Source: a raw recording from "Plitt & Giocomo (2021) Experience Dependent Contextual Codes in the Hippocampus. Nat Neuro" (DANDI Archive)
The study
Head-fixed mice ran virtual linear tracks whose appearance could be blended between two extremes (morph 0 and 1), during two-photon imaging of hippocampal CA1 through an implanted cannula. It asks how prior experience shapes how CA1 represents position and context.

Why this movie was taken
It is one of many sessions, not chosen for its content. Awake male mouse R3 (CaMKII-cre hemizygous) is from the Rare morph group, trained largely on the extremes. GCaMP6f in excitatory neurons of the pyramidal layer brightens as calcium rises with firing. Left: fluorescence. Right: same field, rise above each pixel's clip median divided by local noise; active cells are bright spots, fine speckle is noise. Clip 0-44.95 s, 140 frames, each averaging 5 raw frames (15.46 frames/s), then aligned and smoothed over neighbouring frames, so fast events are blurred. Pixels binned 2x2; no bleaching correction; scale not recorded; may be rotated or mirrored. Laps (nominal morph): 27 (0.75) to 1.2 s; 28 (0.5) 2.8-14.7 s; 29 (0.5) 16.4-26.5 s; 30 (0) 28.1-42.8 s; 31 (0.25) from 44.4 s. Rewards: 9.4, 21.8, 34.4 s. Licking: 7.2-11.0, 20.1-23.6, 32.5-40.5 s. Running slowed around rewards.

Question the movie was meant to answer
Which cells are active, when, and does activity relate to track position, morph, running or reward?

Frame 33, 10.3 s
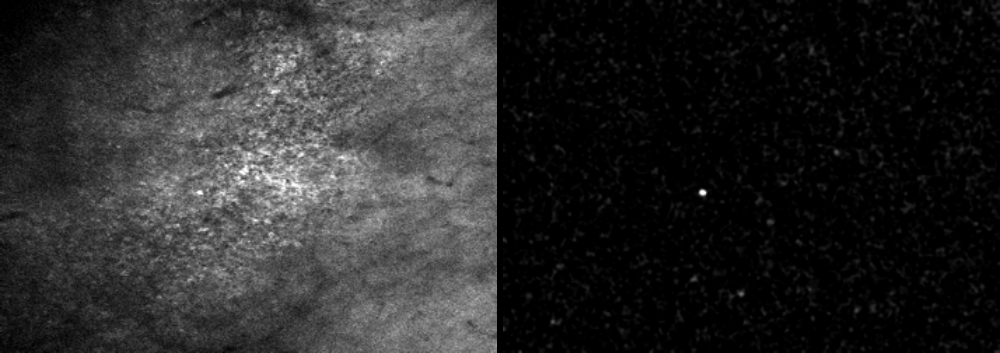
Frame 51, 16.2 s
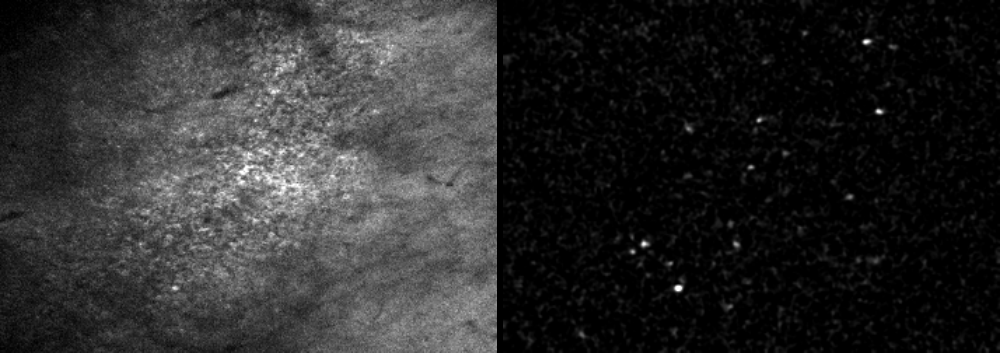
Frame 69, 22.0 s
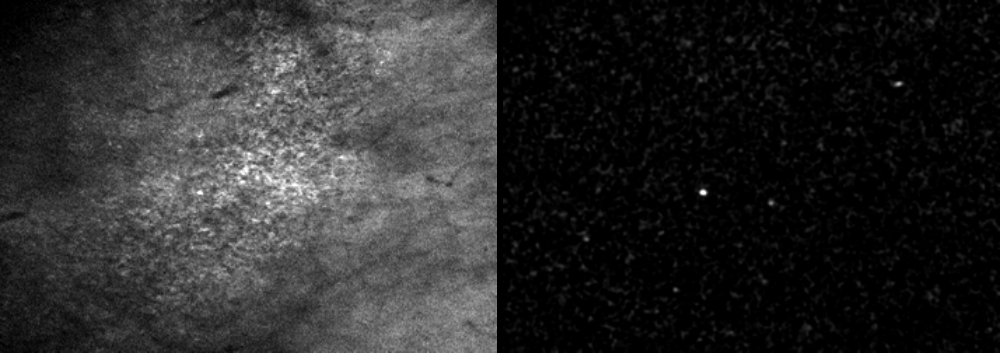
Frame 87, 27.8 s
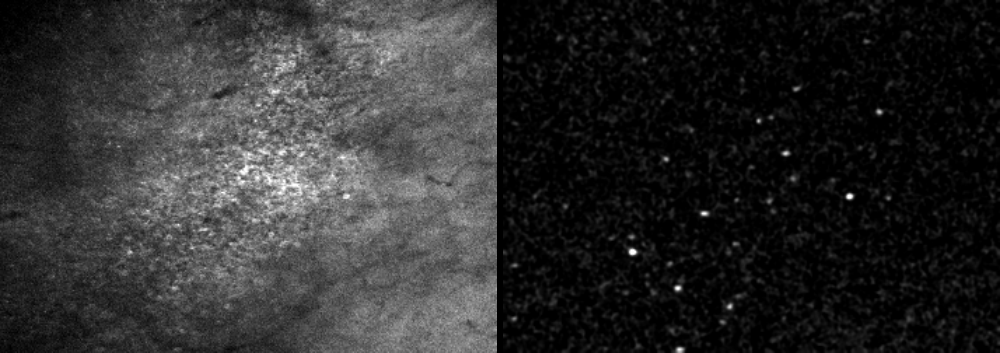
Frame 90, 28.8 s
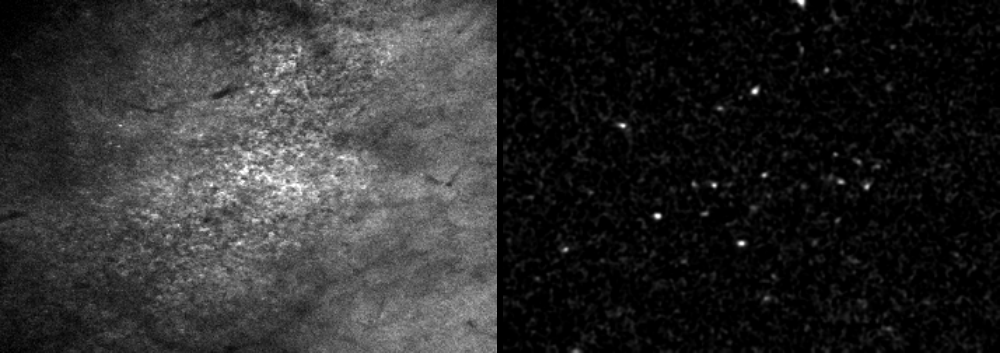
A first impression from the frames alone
One cell becomes strong just after each of three rewards although reward position shifts. The same soma is strong at 10.0-10.3, 22.0-23.0 and 35.9 s, each time when most of the layer is near baseline. The notes place it beyond about 310 cm on lap 28 but at 279-304 cm on laps 29 and 30, and silent at 280 cm on lap 28, so a fixed place field fits poorly. It recurs at morph 0.5 and morph 0. Reward-anchored CA1 cells are known from other work. Here, consumption, immobility or slowing could equally drive it (inference), and it rose weakly before the lap 30 reward.

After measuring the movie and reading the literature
One hippocampal cell fires after each shifting reward
In one 45-second clip of a mouse running a virtual track, one memory-area nerve cell out of 148 active spots lit up within about half a second of all three rewards, although their places differed by up to 31 cm; whether the reward itself drove it is untested.

What could not be tested comes first. The clip has no omitted, unexpected or sham reward, so it cannot show that reward causes the activity. The one available repeat, the same mouse in another session, went against a stable reward cell: its place was matched and silent. Other active cells there also fail to recur above chance (6 of 119, chance 5.3), so the silence is weak evidence. In the second session a dark blob hides the place. No clear match appears in any of four other movies.

What is seen is sound. One soma of 148 active spots brightens after 3 of 3 rewards. The raw fluorescence rises while its surround stays flat, and motion and neighbours do not follow. With the smoothing undone, the first large frame starts 0.46, 0.03 and 0.36 s after reward; for the second reward the order is within one frame. Lick bouts had begun 1.7 to 2.7 s before the rise.

Position alone fits poorly. At 280-290 cm the cell reaches 1, 47 and 42 units on laps 28, 29 and 30; at 310-320 cm it reaches 42 on lap 28 and 3 on lap 30. Rewards differ by only 31 cm and positions are interpolated, so an unstable place field is weakened, not excluded. Slowing and licking alone also fail: the cell is weak in the slow, licking seconds before each reward and at baseline at 38-40 s, when the mouse moved only 3 cm. The record's speed for that window disagrees with its positions. Weaker activity away from reward, up to 20 units, shows that the cell is not purely reward driven.

The cell ranks first in all seven scoring windows, but chance varies from 1 in 3,000 draws in the first window to 18 in 1,000 in the least favourable. The displayed movie averages five raw frames, bins pixels and smooths over time. This blurs onset and could merge two closely overlapping cells, but could not create three bursts at one pixel; a 45-s excerpt could make a sparse cell look more reliable than it is.

The best reading, at about 65%, is one cell tied to reward receipt or something coincident with it. A cue or a stop at that instant remains open. The source paper could not be opened. The nearest paper opened, PMC12229899, from the same laboratory, describes cells that follow a moved reward, some best predicted by its receipt. What remains is a clean single example of a known kind.

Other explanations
1. Cue, brief stop or other event at the instant of reward (about 17%). For: the mouse was almost stationary around at least two of the rewards (310 cm at both 9.4 and 10 s; 289 cm at 34.4 and 36 s, from the record), and any visible cue would move with reward. Against: near-stop at 38-40 s (3 cm in 2 s) with licking gives mean -3.5. That is one case, and the record's own speed for that window is 17 cm/s, which disagrees with its positions. Whether this task has a reward cue could not be checked.
2. Place field near 280-315 cm, variable from lap to lap (about 10%). For: reward places span only 31 cm; weaker activity near 230 cm on laps shows some spatial component. Against: 280-290 cm gives 1, 47, 42 and 310-320 cm gives 42, none, 3 on laps 28, 29, 30; position-matched scoring finds spots at 40-80, 220-240 and 380-420 cm but none at 260-360 cm.
3. Slowing or licking alone (about 5%). For: all bursts fall in slow, licking periods. Against: four such periods without the burst.
4. Chance among many spots (about 2%). For: picked by eye, post-hoc window. Against: checks.
5. Imaging artefact (under 1%). For: averaging, smoothing and clipping of the display. Against: checks.

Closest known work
Nearest opened: PMC12229899 (Sosa, Plitt & Giocomo 2025). Same: laboratory, two-photon CA1, virtual track, cells that follow a moved reward, more of them after it than before. With omissions and a GLM, reward receipt is top predictor for 14.0% of well-fit reward-relative cells, speed for 21.3%; membership turns over between days. Differs: reward moves in blocks; here it moves from lap to lap. Left as new: only this example, with lap-to-lap reward shifts in tracks of morph 0.5 and 0; no new principle.
PMC12229891 (opened; Qian, Li and Magee). Same: goal-referenced CA1 cells clustered after reward. Differs: treadmill belt, stationary consumption period excluded; the authors argue these are not direct reward responses.
PMC13102668 (opened): dCA1 units responding to reward encounter and omission; electrophysiology, place preference.
PMC9086833 (opened): cites Gauthier & Tank 2018 for a small population coding only for reward; that paper itself was not opened.
PMC5461339 (abstract only): CA1 reward signals when a trial's outcome is revealed, rats.

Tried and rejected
Motion, focus or neuropil as source: rejected. Smoothing as source of the reward timing: rejected by undoing it. A shared population response: no second spot scores above 0.21 in step-based windows; the best-correlated spot (r 0.55, y 197, x 375) gives steps of 6, 18 and 7. A post-reward cell sequence: only one other reliable spot peaks after all three rewards (y 35, x 355, +2.8 to +3.9 s), too few. Lick onset or end as the alignment: this cell passes neither; another spot passes lick onset. The same cell in other R3 sessions: silent or obscured, with recurrence of other spots at chance in rec_15970500. Corrected from my first draft: a statement about dwell times had no measurement behind it and is removed, and the 1-in-3,000 chance is now given with six other windows.

